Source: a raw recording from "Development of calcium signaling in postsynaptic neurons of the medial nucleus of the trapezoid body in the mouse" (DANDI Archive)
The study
The medial nucleus of the trapezoid body (MNTB) is an auditory brainstem relay of glycinergic neurons, each driven by a giant glutamatergic synapse, the calyx of Held. Calcium was imaged in slices from mice aged one day to three weeks, spanning hearing onset at about day 12, during receptor agonists or trains of electrical stimuli, to ask how receptor-driven calcium signalling changes with age.

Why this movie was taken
It is one of many recordings across ages and agonists, not chosen for what it shows. AMPA, agonist of AMPA-type glutamate receptors, was applied to a slice from a female postnatal day 8 mouse; application times and doses are not stored. Widefield GCaMP fluorescence brightens as calcium rises. Left: fluorescence, no bleaching correction. Right: dF/F against each pixel's first 40 s, with a rough linear bleaching correction that may distort slow changes (black -10.7%, dark grey none, white +32.2%). Paired light and dark edges suggest movement, slowly darkening cells may be bleaching, bands or uniform shifts may be optical. Motion is uncorrected. Every second raw frame is shown, about 6 s apart, 0 to 595 s, binned 4x4. No spatial scale; orientation may be rotated or mirrored.

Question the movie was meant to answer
Does calcium in the MNTB change during AMPA application at this age, and if so when, where and for how long?

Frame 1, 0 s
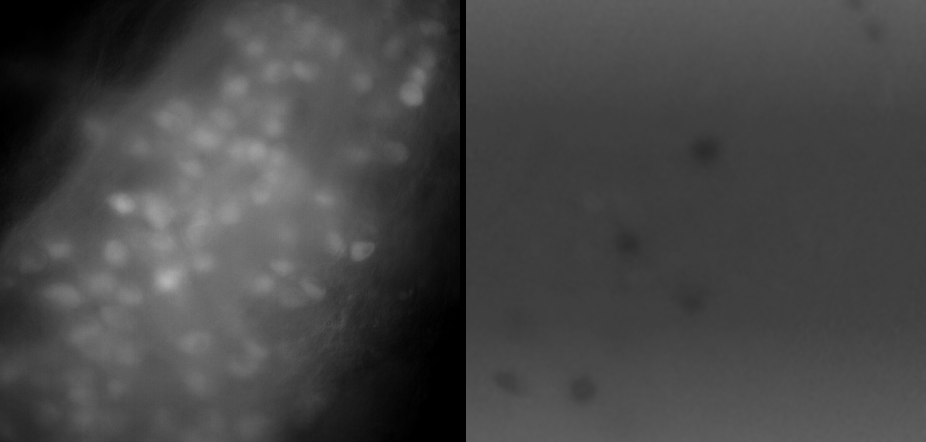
The principal neurons of the MNTB are at rest or nearly so, and GCaMP fills dozens of rounded somata packed into an oblique band, with dimmer tissue, probably fibre-rich, along its flanks. Each neuron is known to receive one calyx of Held, whose glutamate opens AMPA and NMDA receptors; the neuron then fires and releases glycine onto its auditory targets. At postnatal day 8 the mouse is still deaf, and in other work this pathway carries spontaneous bursts that originate in the cochlea, an input a slice has lost.

Bath AMPA bypasses the calyx and tests the receptors directly. Calcium could enter through AMPA receptors lacking edited GluA2, or through voltage-gated channels opened by the depolarization; clearance by pumps, exchangers and buffers would then shape the decay. GCaMP sums these routes and cannot separate them.

Most cells sit close to their 40 s baseline, so no population response is under way. About half a dozen scattered, soma-sized spots lie below theirs, which means those cells will be brighter at some point in the first 40 s, probably through spontaneous calcium transients. Resting brightness differs among cells, but it also depends on GCaMP expression and depth, so it does not rank their calcium. The paler bands across whole rows are optical.

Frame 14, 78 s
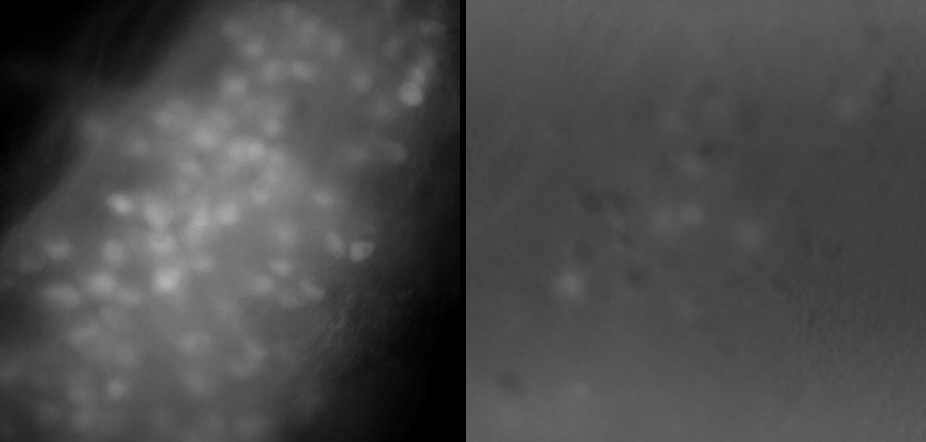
A small, scattered subset of principal neurons is slowly gaining calcium, each on its own schedule, while the population stays near baseline. The cells that began below baseline recovered within about 24 to 36 s. One then peaked modestly and fell back by 54 to 66 s, and another at the lower end of the band dipped again, so these are slow rises and falls over tens of seconds rather than brief spikes. From about 42 to 48 s a different group climbs, including one soma in the lower half of the nucleus that is still rising at 78 s, when it stands about 3% above its surroundings, and a few near its centre.

Neighbours that do not rise argue against a strong, nucleus-wide AMPA response so far. Spontaneous activity is the likelier cause, though a weak early AMPA effect in the most sensitive cells is possible. One of the brightest neurons at the start and several others are dimming, probably from bleaching and a slow tissue and focus shift, which fine paired edges along the flank show; falling calcium cannot be excluded.

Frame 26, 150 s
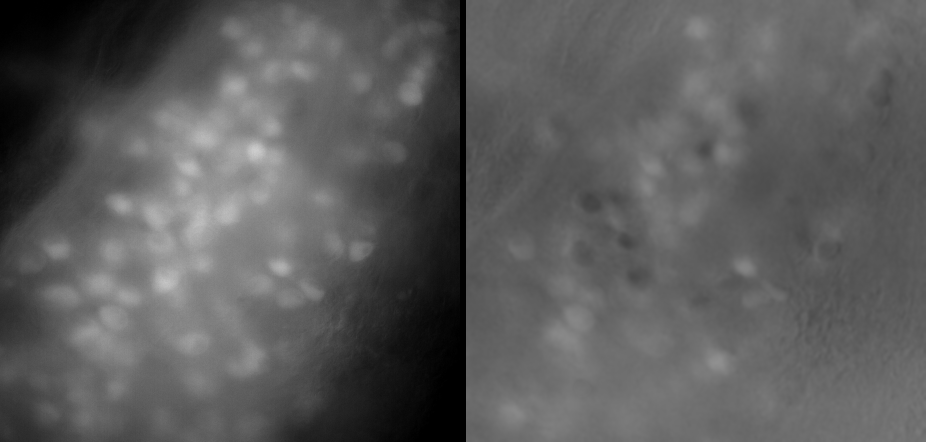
The principal neurons now begin a coordinated calcium rise, the first population response in this recording and probably the arrival of AMPA. Until 138 s activity stayed scattered: the lower soma that was climbing at 78 s levelled off by about 90 s, then faded slowly, while from about 90 s a few others rose, notably one near the flank that gained about 5% over its surroundings by 120 s and stayed up. Between 138 and 150 s many somata brighten together, in the centre, the upper part and the lower end of the band, and several stand out newly in the fluorescence itself, so a uniform optical shift cannot explain it. The synchrony contrasts with the earlier independent rises, but the cells that climbed late and stayed raised could still be early, sensitive responders. In five other AMPA recordings from this study the population signal also starts to rise at about 125 to 155 s, which supports a shared drug arrival rather than a spontaneous event.

AMPA probably depolarizes the cells and opens voltage-gated calcium channels, perhaps with direct entry through receptors. The haze between somata may be neuropil or out-of-focus cells. A cluster of somata remains below baseline, so recruitment is uneven; bleaching, focus shift or poor health could explain them.

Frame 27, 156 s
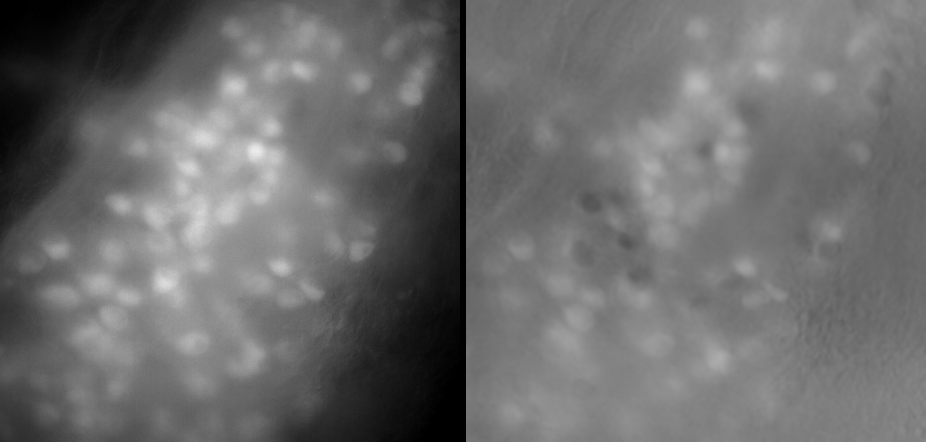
The calcium response is spreading quickly through the nucleus, as principal neurons that were near baseline 6 s ago join it. The steepest gains are in the upper half, where somata around the central cluster and several isolated cells toward the flank now stand out in both fluorescence and dF/F. Cells at the lower end, already raised at 150 s, gain less. There is no clean wavefront, because one soma at the upper edge was already elevated.

This stagger fits AMPA reaching cells at different depths as it washes in, with each neuron rising steeply once depolarization opens enough voltage-gated calcium channels; differences in receptor number or excitability could do the same. The tissue between cells also brightens, partly from scattered light, so the soma-sized contrast is the firmer evidence.

The somata below baseline do not all behave alike. Two of them, including the brightest cell at the edge of the group, begin to brighten over their surroundings in the fluorescence, so they are probably being recruited although their dF/F still looks dark. At least three others only follow the haze, which suggests weak or absent responses there. One of these silent somata showed a spontaneous rise near 30 s, so it is not simply dead or unlabelled.

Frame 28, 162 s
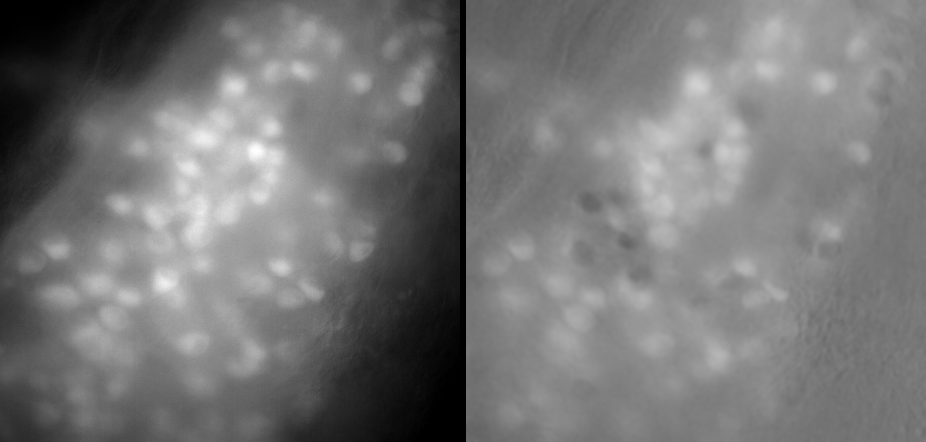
Calcium is still climbing through most of the MNTB, fastest in the central and upper neurons. The central cluster rises further, and isolated principal neurons toward the flank gain clearly: one that had only begun to stand out at 156 s is now a whole bright soma, and others near the upper edge join it. The lower end looks flat and the cell-poor tissue at the upper and lower margins dims slightly, but this is an optical dip across whole rows. Against their immediate surroundings the lower somata still gain a little, so there is no sign that the early responders have reached a plateau.

The one soma near the upper edge that was raised before the response loses contrast because its neighbours are catching up. The continuing spread fits AMPA still washing in, with some cells needing a higher concentration or stronger depolarization; desensitization or channel inactivation is not needed to explain this moment.

Among the below-baseline somata, the same two cells keep brightening in the fluorescence, while the others still only follow the haze around them.

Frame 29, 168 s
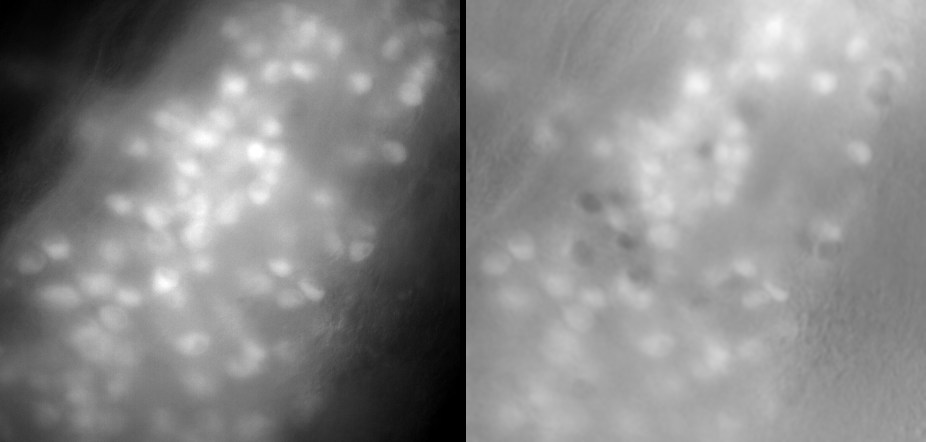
Calcium keeps rising in the uppermost principal neurons, while the central cluster gains little beyond the tissue around it. The group at the upper end of the band brightens most and merges into a bright patch, and the isolated somata toward the flank also gain, keeping their round outlines against a paler surround. Several upper somata still gain on their surroundings, so the AMPA response is building there, while central cells may be approaching a plateau, their entry nearly matched by extrusion and buffering.

Much of the sudden lift since 162 s, including that in cell-poor tissue outside the nucleus, is the recovery of the optical dip at the upper and lower margins, so the upper gain is overstated. In the middle of the nucleus the tissue between cells still gains about 3%. AMPA could be raising calcium in dendrites, deeper neurons or glia, if these express GCaMP, and light scattered from bright somata would add to it.

Two of the below-baseline somata are now clearly brighter in the fluorescence than before the response, above the local haze, so they are recruited; their high starting brightness and earlier dimming keep them dark in dF/F. The rest of that group lightens only with the haze.

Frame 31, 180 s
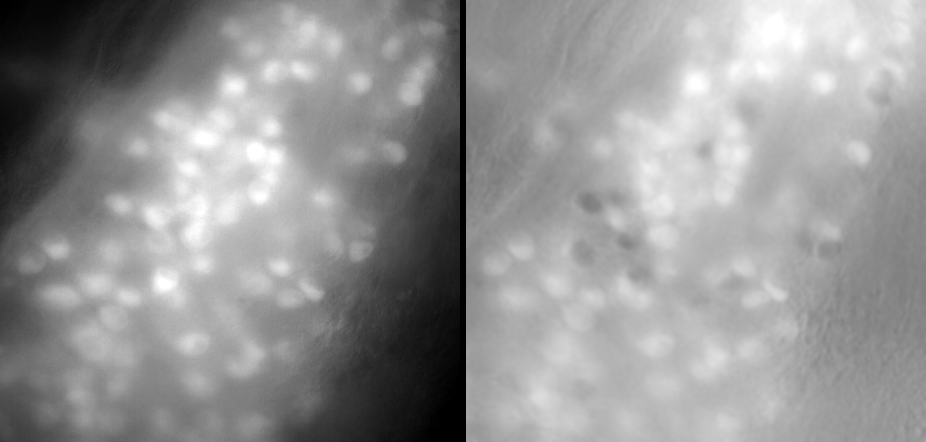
The AMPA response is still growing, and much of the rise is now diffuse: calcium signal climbs between and beneath the somata as fast as in about half of the cells in focus, and faster than in most central ones. The uppermost principal neurons gain most, their patch enlarging until its brightest part reaches the top of the dF/F scale. In the central cluster the tissue between somata fills in, so individual cells stand out less, and isolated neurons toward the flank change little while their surround lifts. This supports a somatic plateau in those cells, with entry and extrusion near balance, while other neurons are still gaining.

A soft, pale area also develops in the cell-poor tissue beside the central cluster. Dendrites or deeper neurons reached later by AMPA are probable sources, with scattered light adding to it; a glial contribution is possible. The lower end keeps brightening, and an elongated neuron near the opposite flank gains steadily on its surroundings.

Of the below-baseline somata, one of the two recruited cells is still brightening. At least three others remain without any rise of their own against this background, which makes a weak AMPA response in them more likely.

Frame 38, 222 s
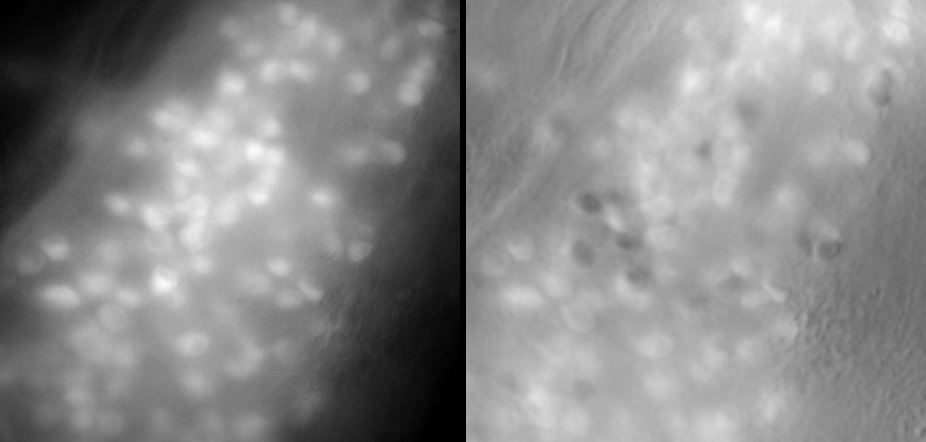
The AMPA response passes its peak and begins a slow, uneven decline. Calcium signal in the central and uppermost neurons peaks at about 186 s and that at the lower end at about 192 to 198 s, with a typical in-focus soma near 23% above baseline. The merged upper patch then shrinks and individual somata reappear; the central cluster also fades gradually, though it stays well above baseline. Haze and cell-poor flank tissue dim too, so part of this loss is probably scattered light or an optical shift.

The decline is not uniform. A blurred soma between the central cluster and the flank brightens from about 174 to 180 s and stays raised, as do a diffuse cell beside an isolated flank neuron, another near the upper corner, and an elongated neuron at the opposite flank that keeps gaining on its surroundings throughout. These may be deeper cells reached later by AMPA, or cells with a higher threshold.

In the early responders, extrusion now probably exceeds entry, as receptors desensitize, calcium channels inactivate or AMPA washes out; continuing late rises argue weakly against complete washout. The two recruited cells of the dark cluster are declining with the rest, while its silent members remain dark.

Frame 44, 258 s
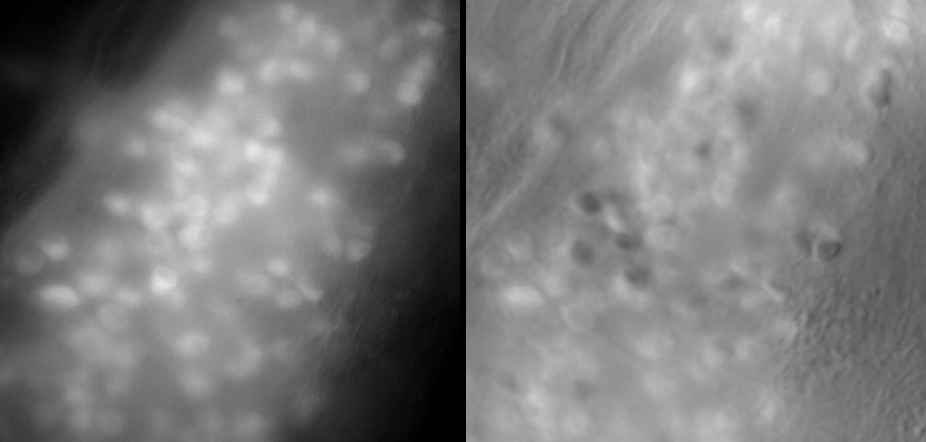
Calcium is falling slowly across the MNTB, though the late-recruited neurons lag behind. The blurred soma between the central cluster and the flank fades steadily from about 228 s and is only weakly raised by 258 s, and the lower-end somata lose contrast too. The cell near the upper corner begins to fall only after about 246 s, and the elongated neuron at the opposite flank has stopped gaining but still stands as high over its surroundings as before. The late rises therefore have ended, which fits washout, though desensitization, channel inactivation and calcium extrusion would also fit.

Recovery is incomplete and much slower than the onset: a typical soma keeps about 60% of its rise. The uppermost neurons, a bright soma above the central cluster and a round isolated cell toward the flank stay clearly elevated, so some entry may persist there, or those cells may clear calcium slowly. The cell-poor flank also darkens, so part of the fall is probably lost scattered light, bleaching or an optical shift. The tissue has been sliding and softening throughout, so bright and dark edges now mark displaced somata as well as calcium.

One soma-sized spot in the upper group becomes darker than its neighbours from about 240 to 246 s. Its calcium may have dropped faster, but a focus change is possible. The silent somata of the dark cluster still show no rise.

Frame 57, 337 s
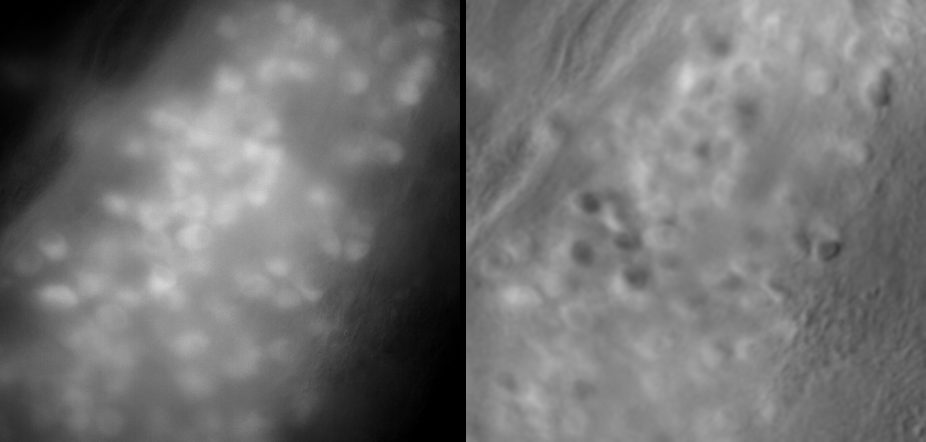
The principal neurons continue a slow return toward baseline, with no new wave of recruitment. Calcium signal falls gradually in the uppermost group, the isolated somata toward the flank and the lower end, where many cells now barely stand out. A typical soma keeps a little under half of its rise, passing the halfway point at about 325 s, but it no longer exceeds its surroundings more than before AMPA, so the remaining signal is largely diffuse. Decay over minutes, after an onset of tens of seconds, fits gradual AMPA washout or desensitization with extrusion slightly ahead of remaining entry. An elongated soma near the flank stays raised though weaker, suggesting lingering entry or slow clearance there. The pale spot above the central cluster is weaker evidence: it lies at the shifted edge of a soma whose own excess has gone.

In the upper and central nucleus, more soma-sized spots become darker than the tissue between them, some with pale rims. Somatic calcium may be falling faster than neuropil signal, but the tissue has by now shifted by about a fifth of a soma width and spread by roughly 1%, and one central soma's outline sharpens in the fluorescence, so displacement, focus drift or swelling is likely to contribute. The single dark spot noted at 240 to 246 s therefore looks like part of a broader change. The silent somata of the dark cluster remain without a rise.

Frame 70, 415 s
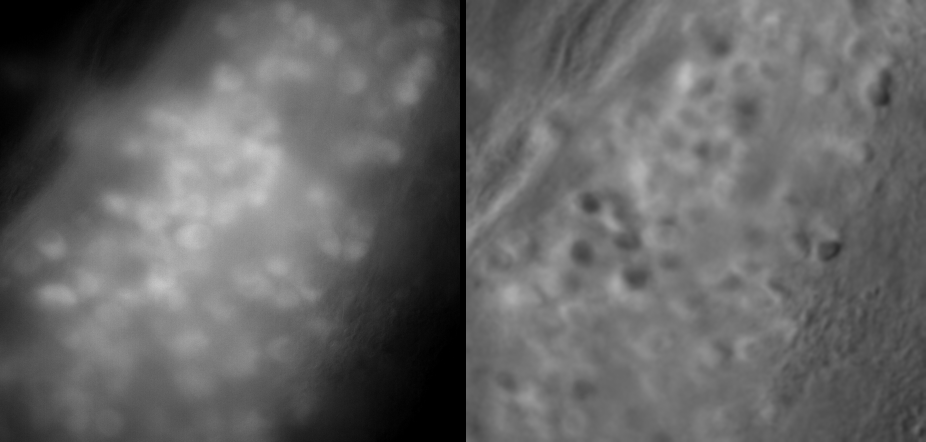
The MNTB is still recovering: the principal neurons no longer stand out above their surroundings, yet the nucleus has not returned to its pre-AMPA level. Roughly a quarter to a third of the rise remains, spread across somata and the tissue between them, and cell-poor tissue keeps a similar share. Diffuse calcium signal, light from deeper neurons or a slow optical change could all hold it up. No cell is newly recruited. The uppermost group and the isolated somata toward the flank lose most of their remaining contrast, while steps between neighbouring frames, strongest at the upper and lower margins, look optical. This tail suits extrusion outpacing a dwindling entry as AMPA washes out or receptors stay desensitized.

The elongated soma at the flank remains raised but weaker, so slow clearance or residual entry there is still plausible. The pale spot above the central cluster persists while its soma loses fluorescence, which fits a displaced edge.

Many upper and central somata now sit below the tissue around them, some as dark centres with pale rims. Real undershoot is possible, but the cells also look softer in the fluorescence, and a flank soma keeps paired light and dark edges, so focus drift, displacement and uneven bleaching are likelier contributors. The silent somata of the original cluster are unchanged.

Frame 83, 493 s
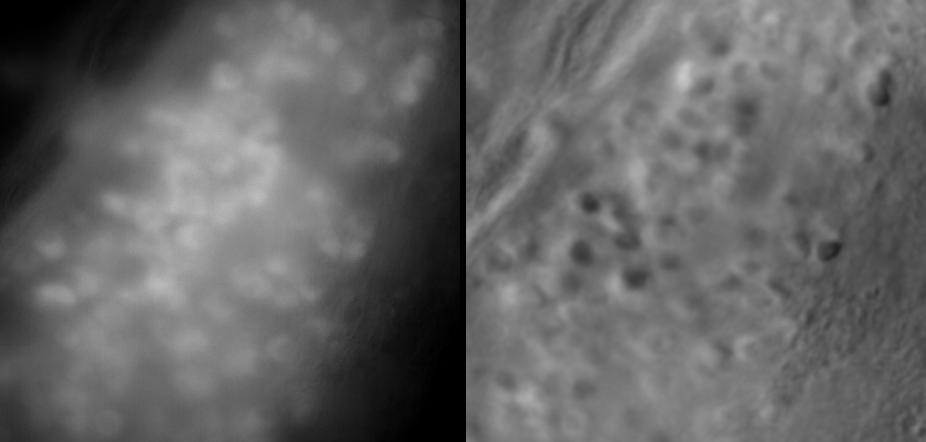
The principal neurons continue a very slow decline, now without visible individual events. From 415 to 493 s no soma shows a clear new transient. In the centre of the nucleus, where frame-to-frame flicker is smallest, the signal still falls and keeps about a quarter to a third of its rise, so calcium extrusion may still slightly exceed entry, with bleaching and focus loss adding to the fall. At the upper and lower margins optical jumps hide any such trend. The scattered slow rises seen before AMPA do not visibly return, perhaps because the cells are less excitable or because residual AMPA keeps channels inactivated, but small events could be missed.

The pale spot above the central cluster keeps its contrast while the soma it borders keeps dimming. Slow clearance or steady residual entry fits that poorly; a lasting shift in position or focus is likelier.

Dark somata with pale rims keep nearly the same pattern and deepen slightly, whereas a calcium undershoot would be expected to recover. Somatic outlines in the fluorescence soften further, including a bright central cell, favouring focus drift and bleaching. The silent somata of the original cluster remain dark.

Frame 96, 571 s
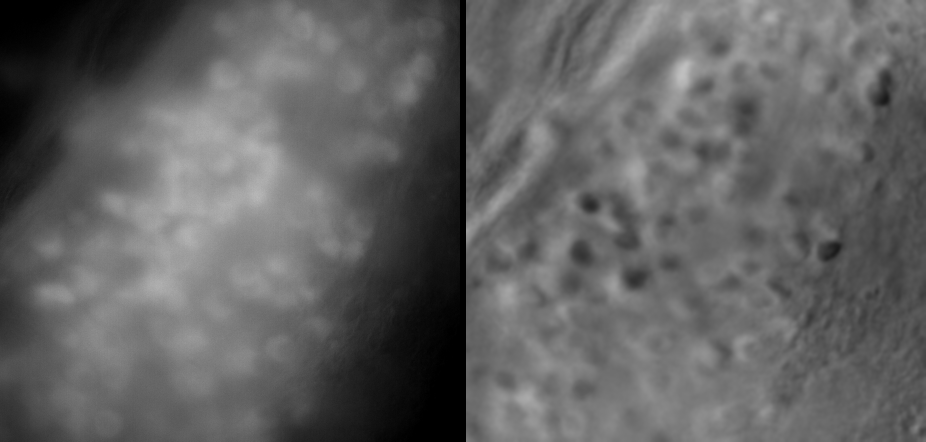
The principal neurons remain quiet, and no soma shows a transient larger than the flicker between neighbouring frames. The central nucleus keeps fading very slowly, by about 1% over this interval, and is still a few percent above its pre-AMPA signal. Calcium entry and extrusion are therefore probably close to balance, with no sign of a second AMPA response or of the slow spontaneous rises seen before the drug. How close this level is to true resting calcium is uncertain, because bleaching, focus loss and the bleaching correction all act on the same slow time scale.

The pale spot above the central cluster keeps most of its contrast, which further weakens slow clearance as the explanation. A lasting shift in focus or position now seems likelier than residual entry, since the dark somata with pale rims are equally fixed and the paired edges of the flank soma persist. Somata soften slightly more in the fluorescence, and the tissue keeps spreading slowly, which could hide small events. The silent somata of the original cluster are still dark and offer no late evidence of recruitment.

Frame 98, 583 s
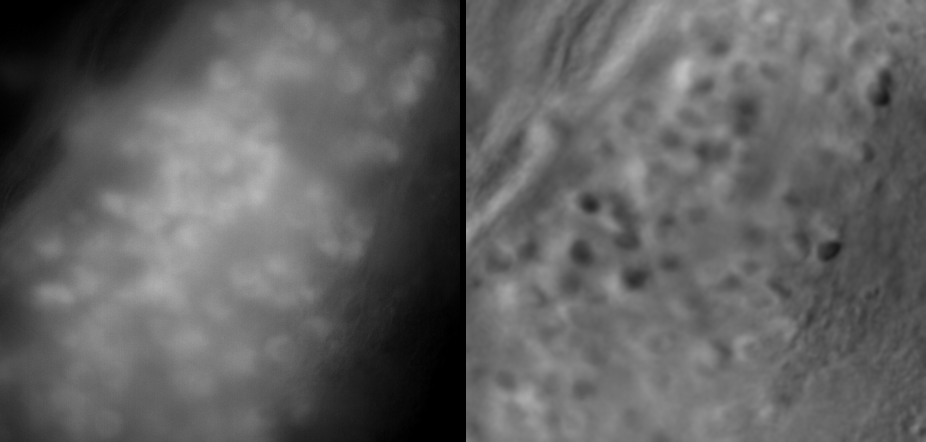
The principal neurons stay quiet: over these 12 s no soma gains or loses calcium signal beyond the flicker between neighbouring frames. The slow fade of the nucleus is too small to follow in so short a time, so calcium entry and extrusion still appear close to balance, and neither a second AMPA response nor the slow, independent rises seen before the drug are visible. Twelve seconds is short for events that lasted tens of seconds, so this stretch adds only a little to the quiet since about 415 s.

The pale spot above the central cluster stays raised, while the dark somata with pale rims and the silent somata of the original cluster keep the same contrast. Such fixed patterns fit a lasting focus or position shift and uneven bleaching better than ongoing calcium recovery, although a stable change in some cells' resting calcium cannot be excluded. Without a later test stimulus, the movie cannot show whether these quiet neurons could respond to AMPA again.

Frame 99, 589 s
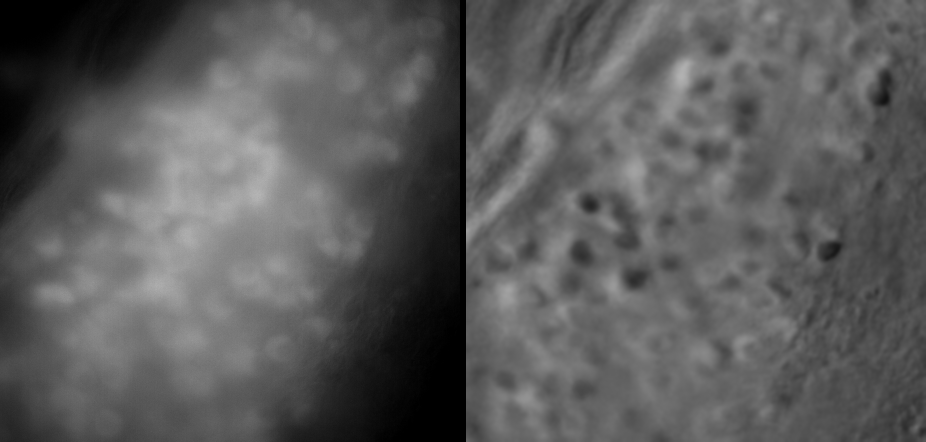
The principal neurons stay quiet, and no soma changes its calcium signal relative to its surroundings over these 6 s. The dF/F drops by almost 4% at the upper and lower margins but by only about 0.3% in the middle of the nucleus, in cells and cell-poor tissue together, which is an optical change like earlier ones rather than a fall in calcium. Dark somata, including the silent members of the original cluster, keep the same contrast with their surroundings, as does the pale spot above the central cluster.

Taken with the earlier notes, the nucleus gave one slow population response: it began between 138 and 150 s, peaked at about 186 to 198 s, fell to half by about 325 s, and has left a diffuse remainder that is still fading. That single rise and fall fits AMPA washing in, then washing out or desensitizing its receptors, with extrusion lowering calcium. Without the application times, these causes cannot be separated, and focus drift and the bleaching correction leave the true final resting level uncertain.

